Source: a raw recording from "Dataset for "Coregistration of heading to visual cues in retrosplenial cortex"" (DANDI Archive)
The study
The authors image calcium activity in mouse posterior dysgranular retrosplenial cortex, in local excitatory neurons or in incoming axons, to ask how this cortex relates the sense of heading to visual landmarks. Awake mice are head-fixed under a two-photon microscope inside a round, air-floated chamber with visual cues on its wall.

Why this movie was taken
It is one of many recordings, not chosen for what it shows. A motor turns the chamber (wall and floor) around female mouse SKKS089; this is the second of two wall-cue sets, swapped between recordings, in the first rotation block, lit according to the protocol. Excitatory neurons express GCaMP6s (Slc17a7-Cre; brighter when calcium rises with firing). One grey fluorescence panel, 1.36 µm per pixel, about 650 µm across. 150 frames, 0.4 s apart, 0 to 59.6 s (10 raw frames/s as in the paper; the file states about 20). Heading starts at 57° and advances about 20° per second; full turns end at 18.0, 35.8 and 53.5 s. Cue positions were not recorded. Four raw frames are averaged per frame, sideways motion is corrected, focus shifts remain, with light smoothing and fixed contrast. The picture may be rotated or mirrored.

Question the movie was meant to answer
Does the activity of individual neurons vary with heading relative to the chamber, and is any such variation repeated from turn to turn?

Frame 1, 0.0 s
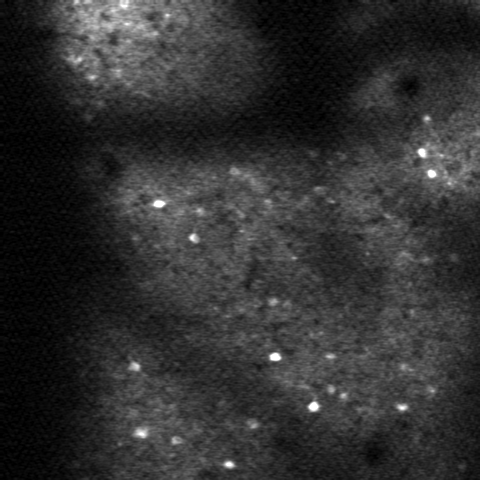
Excitatory neurons of dysgranular retrosplenial cortex sit here in a mesh of dendrites and axons. In other work, this region combines visual landmarks with head-direction signals from anterior thalamus and postsubiculum, and some of its cells fire over a limited range of headings. When a neuron fires, calcium enters and GCaMP6s brightens within a fraction of a second, then fades over a second or more, so at 20° per second a brief burst would smear across tens of degrees. Because the head is fixed while wall and floor turn, the vestibular organs sense no head turn; any tuning must come from the cues, from movement over the floor, or from an internal estimate these update.

At a heading of 57°, only a scattered minority of cell bodies stand out, about nine strongly and others faintly, above a diffuse neuropil glow. The brightest are probably active or recently active, though high resting indicator could look the same in one frame. A few dimmer cells are rings, as expected when the sensor is kept out of the nucleus. The broad dark bands are probably shadows of overlying vessels, where silence cannot be judged. Tuning requires a cell to brighten again at the same heading, about every 18 s.

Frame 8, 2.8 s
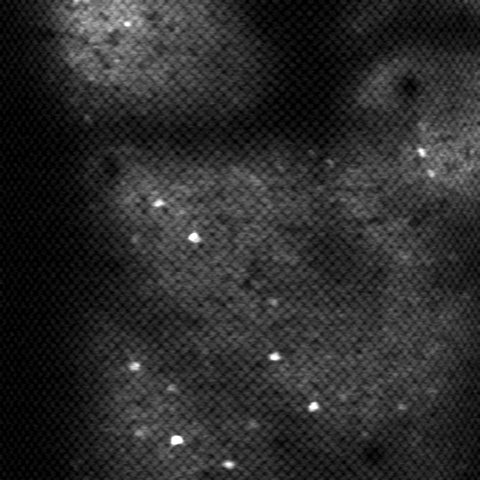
Over about 56° of rotation the set of active neurons changes cell by cell, as expected if each has its own drive. In the lower left, a cell that begins as a dim ring, with its nucleus free of sensor, fills and saturates within 0.4 s, shows fine processes and stays bright. It probably began with a strong burst and then kept firing, since GCaMP6s decay alone should have begun to dim it. Its neighbour about 50 µm away fades over the same seconds, so nearby cells are not driven together. A weaker cell above them brightens by 0.8 s and then declines. The lower of the two cells left of centre dips, then brightens sharply at 2.0 s, at a heading of about 97°, while its upper partner weakens slightly.

Several initially bright cells dim gradually, including one of the right-hand pair, which fits calcium clearing after firing drops. The neuropil texture around these cells holds steady, which argues against a focus shift, though interference near 2.8 s hides faint cells. One pass cannot separate heading tuning from spontaneous activity; the same headings return near 18–20 s.

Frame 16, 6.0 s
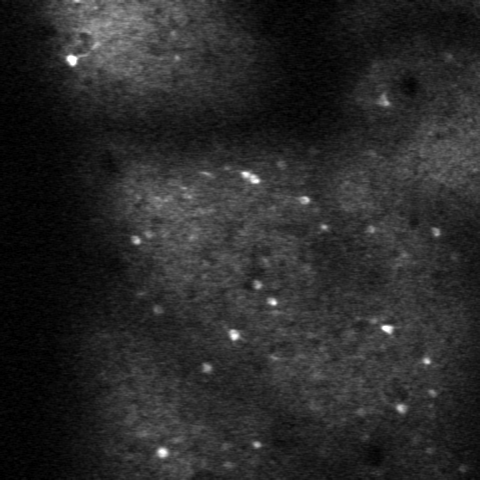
Much of the turnover between headings of about 113° and 177° probably comes from a different layer of neurons entering focus, so it cannot be read as a new ensemble firing. Almost every earlier bright cell disappears while a different set emerges. The small unlabelled profiles in the neuropil also change, and a pair of adjacent bright structures resolves from one elongated streak, neither of which calcium would produce. The broad shadows and round dark spots persist, as expected for superficial and penetrating vessels.

The move is gradual, starting at about 3.6 s. Two lower-central cells begin to fade before it and lose roughly 40 to 50% of their brightness between 2.8 and 4.0 s, a pace that suits calcium clearance, so they may have stopped firing before the plane left them. The saturated cell left of centre holds until about 4.4 s before fading. The upper-left neuron brightens from 4.0 s and shows a fine process by 6.0 s; firing may contribute, but is inseparable here from entry into the plane.

If brain motion follows the rotation, even turn-by-turn recurrence could mimic heading tuning.

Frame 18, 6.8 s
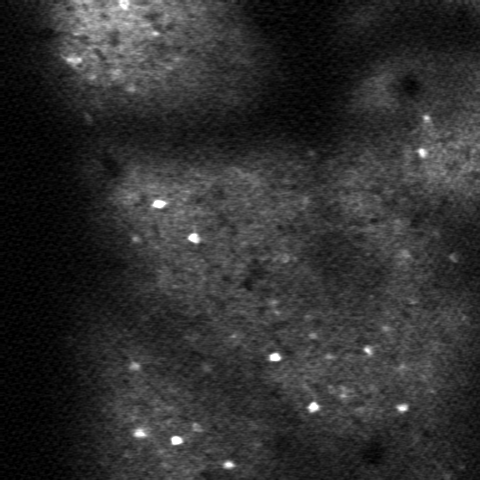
The cortex probably moves back through the focal plane between headings of about 177° and 193°, so this second turnover is again mostly a change of depth, not of firing. At 6.4 s both sets of neurons are visible, the outgoing one dimming as the incoming one brightens. By 6.8 s the bright cells sit where the early notes placed them: two left of centre, a right-hand pair, and a lower-left pair about 50 µm apart with a weaker cell above. The unlabelled profiles change too, sharpening in the upper-left neuropil, where the neuron with the fine process fades.

The outward drift took more than two seconds, but the return takes less than one. A movement so abrupt could come from the animal's own behaviour, perhaps running or a posture change, though a link to rotation remains possible. In other awake mice the cortex can shift by several micrometres along the optical axis during such behaviour (PMC7318612). The lower-left cell is saturated again, so its calcium either stayed high or rose while it was out of view. Calcium while these neurons were out of plane is unknown.

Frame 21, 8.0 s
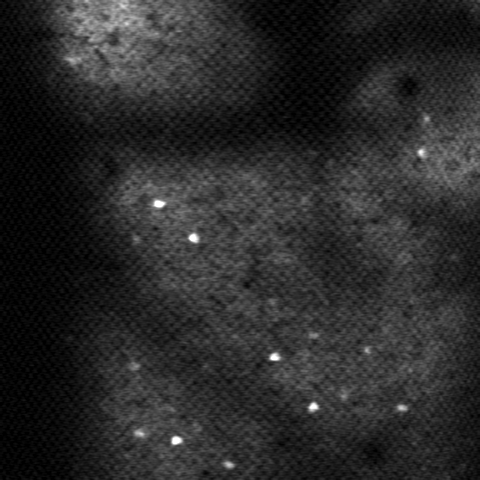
The same layer of neurons stays near focus from about 193° to 217°, and no cell clearly switches on. Instead, most neurons that are not saturated dim together: the left member of the lower-left pair, the lowest cell, the lower-right cell and many faint cells lose brightness step by step, to a little over half on average by 8.0 s. Shared dimming at this pace fits calcium clearing after a common burst, perhaps linked to the movement suspected earlier. The neuropil, whose dendrites and axons carry the same sensor, darkens with them. Some residual drift in depth could add to it, because small bright profiles in the upper-left tissue fade, but most cells keep their outlines. Interference from 7.6 s makes the faintest cells and the texture harder to judge.

The two neurons left of centre, the two lower-central cells and the right member of the lower-left pair stay at or near saturation, which can hide a modest decline, so persistence does not prove continued firing. A decline shared by so many cells is not what separate heading preferences would predict.

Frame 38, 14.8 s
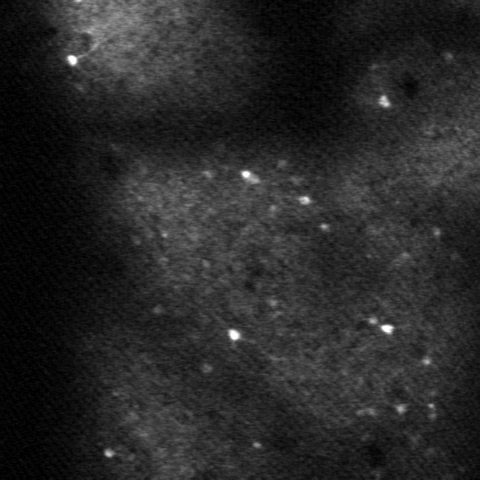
Depth and firing both change here. From 217° the tissue drifts slowly. By 10.0 s, near 258°, the upper-left neuron and other members of the alternate layer have brightened while the upper left-of-centre neuron and the right lower-central cell have dimmed; within 0.4 s both changes reverse, so the plane probably snapped part of the way back. Two lower-central neurons about 60 µm apart change oppositely through this reversal: one falls from saturation to faint by 12.0 s, while its upper-right neighbour brightens by 10.0 s and stays bright. Separate firing histories are therefore plausible, the first cell clearing calcium and the second recruited, though a slight tilt could contribute.

By 12.4 s the upper neuron of the left-of-centre pair is replaced by speckled processes, and by 13.6 s neurons from both earlier layers coexist. At 14.8 s, near 353°, the deeper or shallower set from 6.0 s has returned, including the upper-left neuron with its fine process and the adjacent bright pair. Brain movement in depth therefore probably explains most of this turnover, more gradually than before.

The two excursions peak roughly half a turn apart, so behavioural and twice-per-turn mechanical causes both remain open. Neither shows heading tuning.

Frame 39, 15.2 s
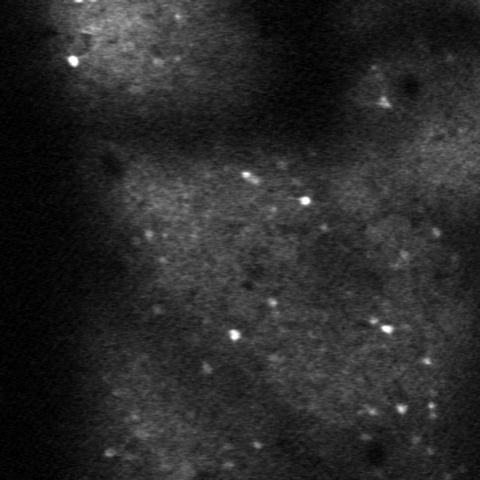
The imaged layer probably keeps moving in depth as heading passes about 1°, by perhaps a few micrometres, so most changes here are again not firing. The upper-left neuron stays saturated, but its fine process drops out of the plane within 0.4 s. The upper-right cell changes from a compact body to a dimmer triangular profile with short processes. Small cells emerge in the upper-left neuropil and at the left edge of the central tissue, while another left of the adjacent bright pair vanishes.

The neuron just below and right of that pair changes from a ring to a filled, saturated body with a thin process. A section leaving its sensor-poor nucleus would do this; a calcium rise could contribute, but saturation hides the difference. The lower-left cell dims to a faint ring, which fits movement, calcium clearance or both.

Because the depth is still shifting, 14.8 s need not have been the peak of this excursion, which weakens the half-turn spacing suggested earlier.

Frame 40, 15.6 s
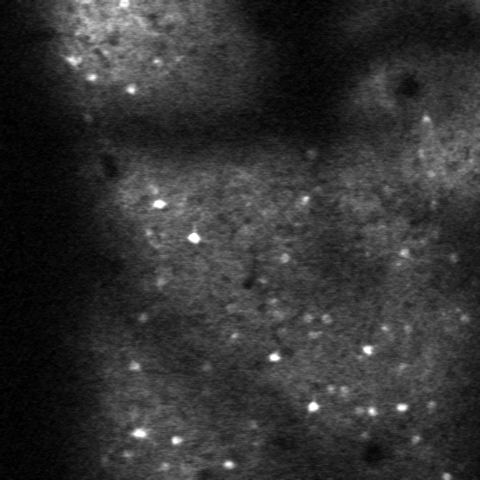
The cortex probably snaps back in depth between headings of about 1° and 9°, returning the original layer of neurons to the focal plane, so this turnover is not a new ensemble firing. Within 0.4 s the two neurons left of centre, the lower-left pair and the lowest cell reappear together, while the adjacent bright pair and the triangular upper-right profile vanish and a saturated cell below centre falls to a faint spot, faster than GCaMP6s clears. The upper-left neuropil also gains fine dark gaps, probably unlabelled cell bodies and small vessels, which calcium could not produce.

The left-of-centre neurons return saturated, so they either kept calcium high or fired out of view.

This return comes 8.8 s after the one at 6.8 s, about 176° later, so the half-turn spacing I discounted at 15.2 s regains support. Two returns cannot separate a mechanical cause from behaviour; a third near 24.4 s would favour the chamber.

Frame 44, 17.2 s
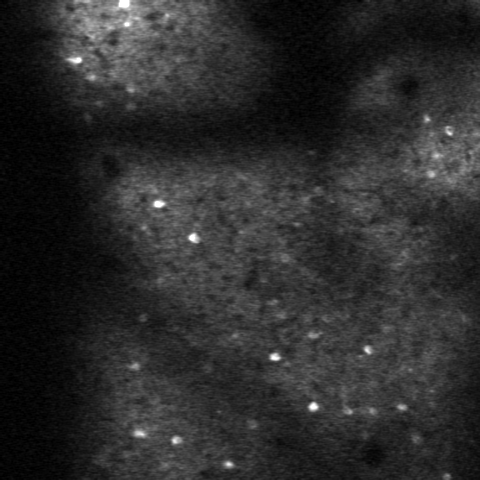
Many neurons dim together from about 9° to 41°, and calcium clearing after shared activity around the return is the likelier reason. Cells that were not saturated lose about half their brightness in 1.6 s, a pace that suits GCaMP6s, while the neuropil texture and the dark gap near the centre keep their form, so depth probably changed little. A small drift or tilt remains possible, because a faint pair above the lower-right row loses its round outlines as a fine process appears there. A few neurons brighten instead: a small cell in the upper-left neuropil and, by 17.2 s, a ring-shaped neuron at the far right. The ring fits a section through a nucleus that excludes the sensor, and its gradual rise could be new firing. Because similar dimming followed the 6.8 s return, shared activity may accompany these movements, as suggested at 8.0 s.

The two neurons left of centre stay saturated, as they did near 193–217°. Brightness at such distant headings argues against a single narrow tuning peak, but high resting fluorescence could also explain it.

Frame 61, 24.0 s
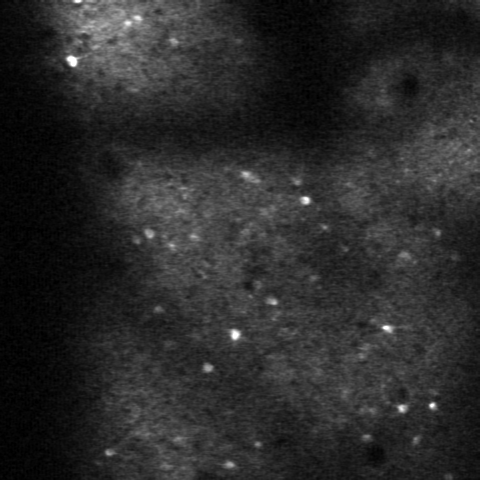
The cortex has probably shifted in depth again, bringing up the neurons of the alternate layer near 177°, the same heading as at 6.0 s, one turn earlier. The upper-left neuron again saturates and extends its fine process, the cell below centre that faded at 15.6 s is bright again, and the two left-of-centre neurons and the lower-left pair are lost. The shift is gradual at first, and most of the swap follows by 24.0 s. This recurrence makes chamber-linked movement more likely than the behavioural cause favoured at 6.8 s, although the predicted return near 24.4 s is still untested.

Before the swap, the right lower-left neuron and the neuron well above it brighten together near 65°, as they did in the first turn. The neuropil texture is steady then, so this is probably firing and could be heading-related, but the weaker cell that flared in the first turn stays dark, and two passes do not establish tuning. Other activity does not repeat: two upper-left neurons are saturated by 22.0 s, near 137°, yet were dim at a similar depth and heading one turn earlier.

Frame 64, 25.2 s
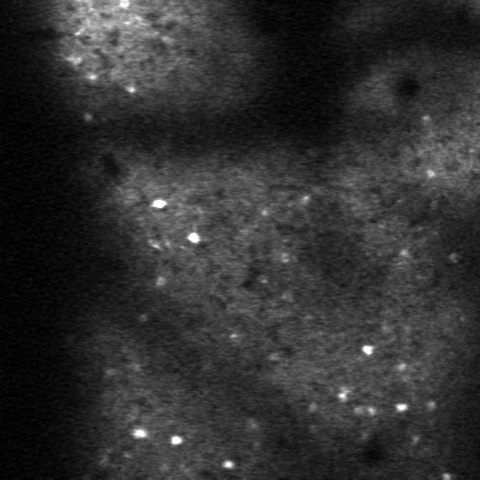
The cortex returns in depth for a third time, between headings of about 185° and 201°, so the original layer of neurons replaces the alternate one without a new ensemble having to fire. At 24.4 s the alternate layer still dominates. By 24.8 s cells from both layers are visible, and by 25.2 s the two left-of-centre neurons and the lower-left pair are saturated. Meanwhile the upper-left neuron disappears and the cell below centre falls to a faint spot. The upper-left neuropil regains its fine dark gaps, as at 15.6 s, which calcium could not produce.

This return falls within about 10° of the one in the first turn and close to the predicted time, strengthening the link to the chamber. Mechanical wobble and a posture change repeated at this heading both remain possible. Neurons entering focus here would show a repeatable heading "peak" even with constant calcium. The left-of-centre pair is also saturated near 9–41°, which still argues against a single narrow tuning peak.

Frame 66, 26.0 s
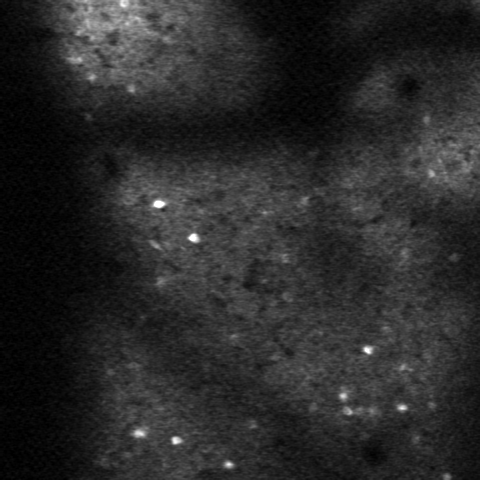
The neurons dim together again after the return, from about 201° to 217°, and calcium clearing after shared activity is the likelier reason. Unsaturated cells lose about a third of their brightness in 0.8 s, while the neuropil texture scarcely changes and most cells keep their outlines. Cells along the lower edge of the upper-left tissue fade stepwise, as do several faint central cells and the left member of the lower-left pair. At the left end of the lower-right row a small neuron does the opposite, faint at 25.6 s and distinct by 26.0 s, through new firing or a slight local drift. A neuron emerged there about a second after the previous return too, near 35°, so its appearance follows the movement rather than one heading.

Similar dimming has now followed three returns, at headings nearly half a turn apart, which strengthens the idea that a burst of activity accompanies each one. The two neurons left of centre stay saturated, which hides any modest change in their calcium.

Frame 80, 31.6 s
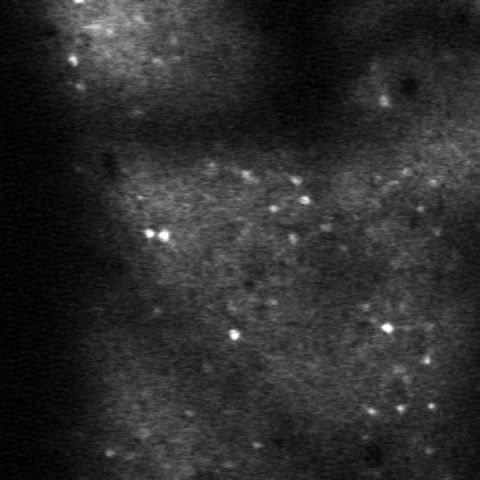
The upper-left neurons are the best candidates here for real firing. Between about 235° and 259°, two or three saturate while the fine dark gaps around them stay visible. A slow drift in depth begins over these seconds, but the rightmost of them was dark at a similar depth in the first turn, so depth alone does not explain its brightness. A left-edge neighbour joins by 275°. A triangular neuron beside a stable dark spot near the centre also brightens, peaks near 259° and fades. Cells elsewhere leave view one by one: the upper left-of-centre neuron and the left member of the lower-left pair fade by 28.0 s, while their partners last to 29.6 s.

The cortex then shifts faster in depth. By 30.8 s, near 316°, the upper-left cluster and its dark gaps have largely gone, and the cell below centre is saturated. Another pair, just below the position of the upper left-of-centre neuron, jumps to saturation between 31.2 and 31.6 s while the cell below centre holds steady. One of the two was barely visible on earlier visits to this layer, so it probably fired. This layer returned at similar headings one turn earlier, strengthening the twice-per-turn link to the chamber; a return near 33.4 s would support it further.

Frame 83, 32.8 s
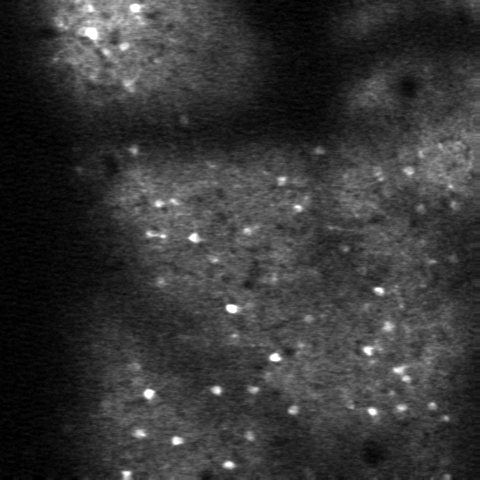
A burst of activity probably spreads through the cortex as the original layer returns to focus, near 348° to 356°. Bright cell bodies triple from about nine at 32.0 s to about 27 at 32.8 s, well above the 14 to 18 seen at the three earlier returns. Several were not evident on any earlier visit to this layer: a neuron above the lower-left pair that now outshines both, one to its right, and one at the lower-left edge. The neuropil glow also rises. The layers differ slightly from earlier returns, so depth may account for some newcomers.

The depth change itself is clear. At 32.4 s the layers overlap, with the fading cell below centre coexisting with one emerging just above it. By 32.8 s the lower left-of-centre neuron is bright and the upper one weaker than at earlier returns, the pair that flared at 31.6 s is reduced to a thin streak, and the upper-left tissue regains its dark gaps, which calcium could not produce. That tissue still shows the alternate layer at 32.4 s, after the lower cells have begun to appear, so the plane probably crosses the cortex at a tilt.

This return comes roughly 15° earlier than in the previous turn, so chamber-linked movement gains support, but with looser timing.

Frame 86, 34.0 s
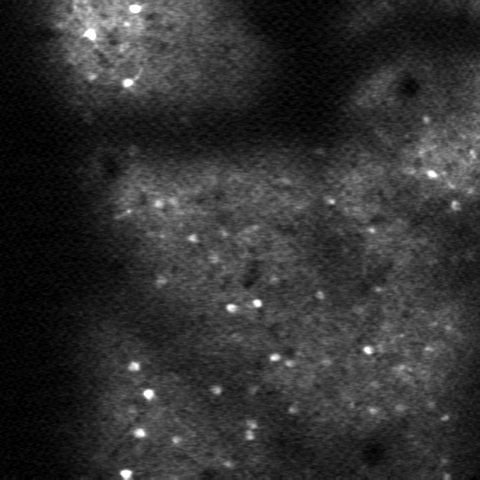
The burst recruits further neurons from about 356° to 20° while its first members begin to fade. At 33.2 s neurons at the far right, in the lower left and in the upper left, one with a curved process, brighten within 0.4 s. About 35 µm to the right of the new neuron above the cell below centre, another appears at 33.2 s and saturates by 33.6 s; it was not evident in the first two turns. The lower-right neurons and several upper-central cells fade over 1.2 s, a pace that suits calcium clearance.

The cortex also moves slightly in depth. The pair that flared at 31.6 s is lost as a fine process appears nearby, and an elongated dark gap near the centre sharpens, neither of which calcium would produce, so some of the exchange is not firing.

Neurons that dominated the first two turns already weaken. The upper left-of-centre neuron stays well below saturation, its lower partner dims, and the right member of the lower-left pair loses half its brightness, although the first two were saturated across these headings one turn earlier. Their signals are therefore not repeating faithfully, whether because their calcium differs or because the plane now cuts a different depth.

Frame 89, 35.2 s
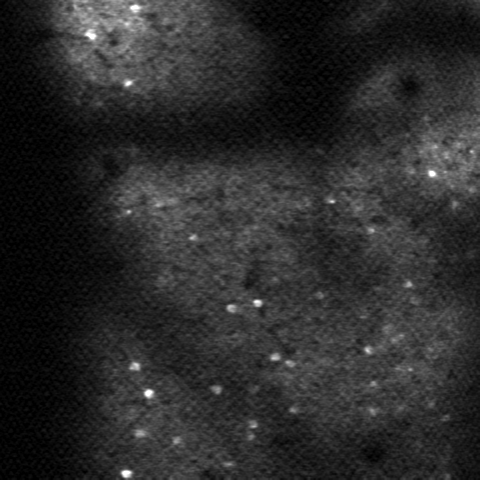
The burst subsides from about 20° to 45°, and calcium clearing is the likelier cause of the shared dimming, because the neuropil texture holds steady. Many cells fade stepwise, including the lower left-of-centre neuron, the new neuron above the cell below centre and the right-hand cell of the lower-right row. The upper-left neuron loses sight of its curved process as it dims. A slight drift may add to this, since fine speckles appear beside that lower-right cell.

Some differences are local. The left member of the lower-left pair fades from saturation, mostly after 34.4 s, while the neurons above and below it stay bright. The cell that saturated at 33.6 s also persists, so it was no momentary flicker and probably keeps firing. A small neuron right of centre emerges only at 35.2 s.

Both left-of-centre neurons are now well below saturation at headings where they stayed saturated last turn. The right member of the lower-left pair remains dim; brightening near 65° would repeat its earlier sequence.

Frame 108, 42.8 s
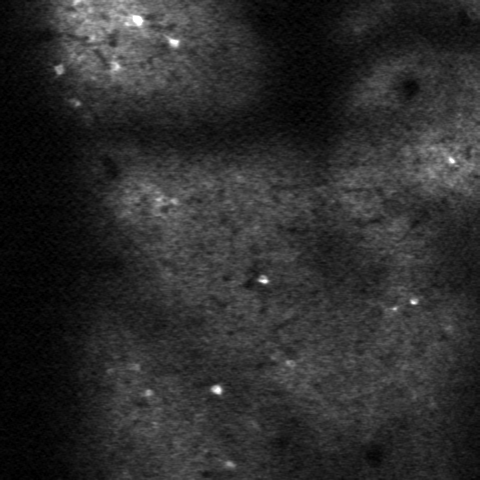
Between headings of about 45° and 199° the active set is slowly replaced while the cortex stays near one depth, so most of this is probably neurons starting and stopping firing. From 37.2 s the neuropil texture is steady and resembles that of the settled layer in the first two turns. Yet the left-of-centre pair is nearly gone by 37.6 s, the upper one recovering only briefly, and the right member of the lower-left pair fades out, although all three were bright at a similar depth before.

Other neurons take over. In the lower centre, one brightens to saturation by 36.4 s, near 69°, while its neighbour about 20 µm away does not; it later dims to a faint ring at 42.8 s, as calcium clears. Another, farther left, is saturated from about 94° to the end, so its activity spans more than 100° of heading. One beside the dark gap near the centre is bright by 38.0 s, one at the right by 39.6 s, and several in the upper left by 41.6 s.

The brightening near 65° did not repeat in the lower-left neuron. The alternate layer does not appear near 177°, as it had in both earlier turns, so the depth excursion is skipped and cannot be an obligatory effect of the chamber's position.

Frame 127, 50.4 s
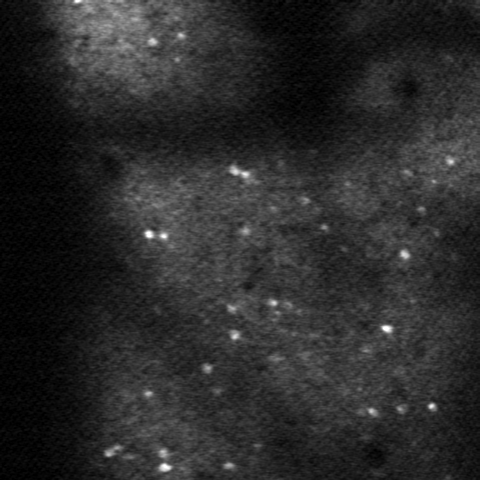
The upper left-of-centre neuron resumes firing here. It is faint at 43.2 s, bright 0.4 s later and near saturation by 44.0 s, around 224°, and it stays bright past 48.0 s while its lower partner remains dark. The cortex holds nearly the same depth from about 199° to 273°, with the dark gap near the centre and the neuron beside it persisting to 46.4 s, so a real calcium rise is much likelier than entry into focus. A lower-left cell flares and fades at 44.0 s, as a far-right curved process sharpens.

The neuron beside the dark gap fades by 48.0 s. By 49.2 s, near 330°, a right-hand cell saturates while its lower neighbour dims; drift has begun by then, so depth may contribute. By 50.4 s many neurons, including the lower-right row, appear together and the upper-left dark gaps blur.

This is probably another change of layer. No excursion occurred near 177–199° in this turn, but a swap near 354° recalls earlier turns, so chamber-linked motion is inconsistent rather than excluded.

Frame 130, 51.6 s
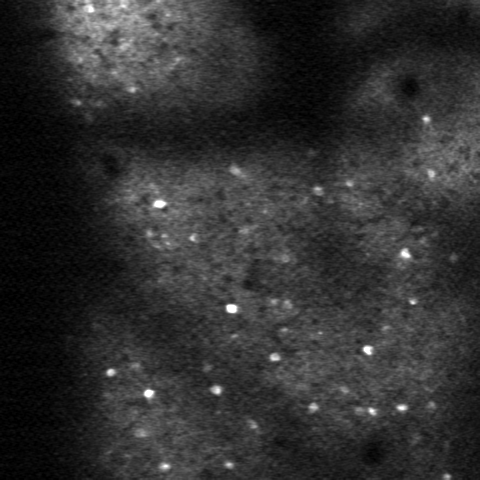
The cortex probably jumps back in depth as heading passes from about 2° to 18°, restoring the original layer, but not the original set of active neurons. The reversal is not smooth: at 50.8 s the lower-right row dims and the cell below centre saturates, so the plane first moves slightly further toward the alternate layer. By 51.2 s both layers overlap. By 51.6 s the pair just below the upper left-of-centre neuron is reduced to a smudge, and the upper-left tissue shows sharp dark gaps, which calcium could not produce.

The neuropil resembles that of the first two turns closely, so differences between cells probably reflect firing. The upper left-of-centre neuron is saturated, but its lower partner is only moderately bright, and the right member of the lower-left pair is dark, though it was bright whenever this layer returned in those turns. In their place, neurons first bright at 32–33 s dominate: one just above the cell below centre and one above the lower-left pair.

This layer also returned near 1–9° and 348–356° in earlier turns, so chamber-linked motion regains support. The upper left-of-centre neuron is saturated at 18°, where it had been dim one turn earlier, so its brightness is not set by heading alone.

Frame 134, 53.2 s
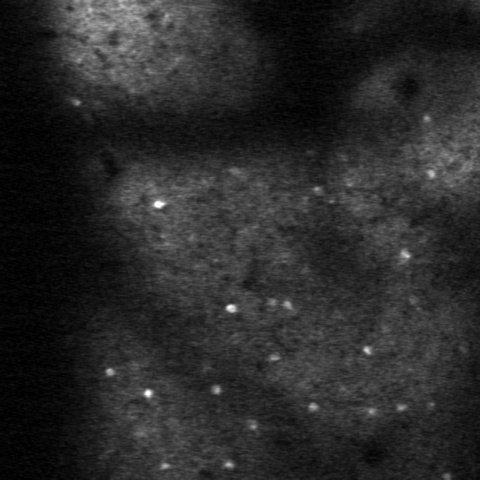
Many neurons dim together again as heading passes from about 18° to 51°, and calcium clearing after the activity around the return is the likelier reason. Unsaturated cells fall to a little over half in 1.6 s, while the neuropil texture and most outlines hold. The lower-right row and two right-hand neurons fade stepwise, as do a cluster of small profiles in the left-central tissue and two cells in the upper-left tissue. A little settling in depth may add to it: a fine curved dark gap, probably a capillary, appears near the centre from 52.0 s, and a faint cell right of the bright neuron above the cell below centre gains a thin process.

The upper left-of-centre neuron stays at or near saturation, although it was faint by 45° one turn earlier, while its lower partner falls from moderate to faint. The right member of the lower-left pair stays dark at a depth where it had been bright in the first two turns. The cell above that pair, bright since the return, declines slightly. Neurons in the same layer have thus changed their firing independently, and not according to heading alone.

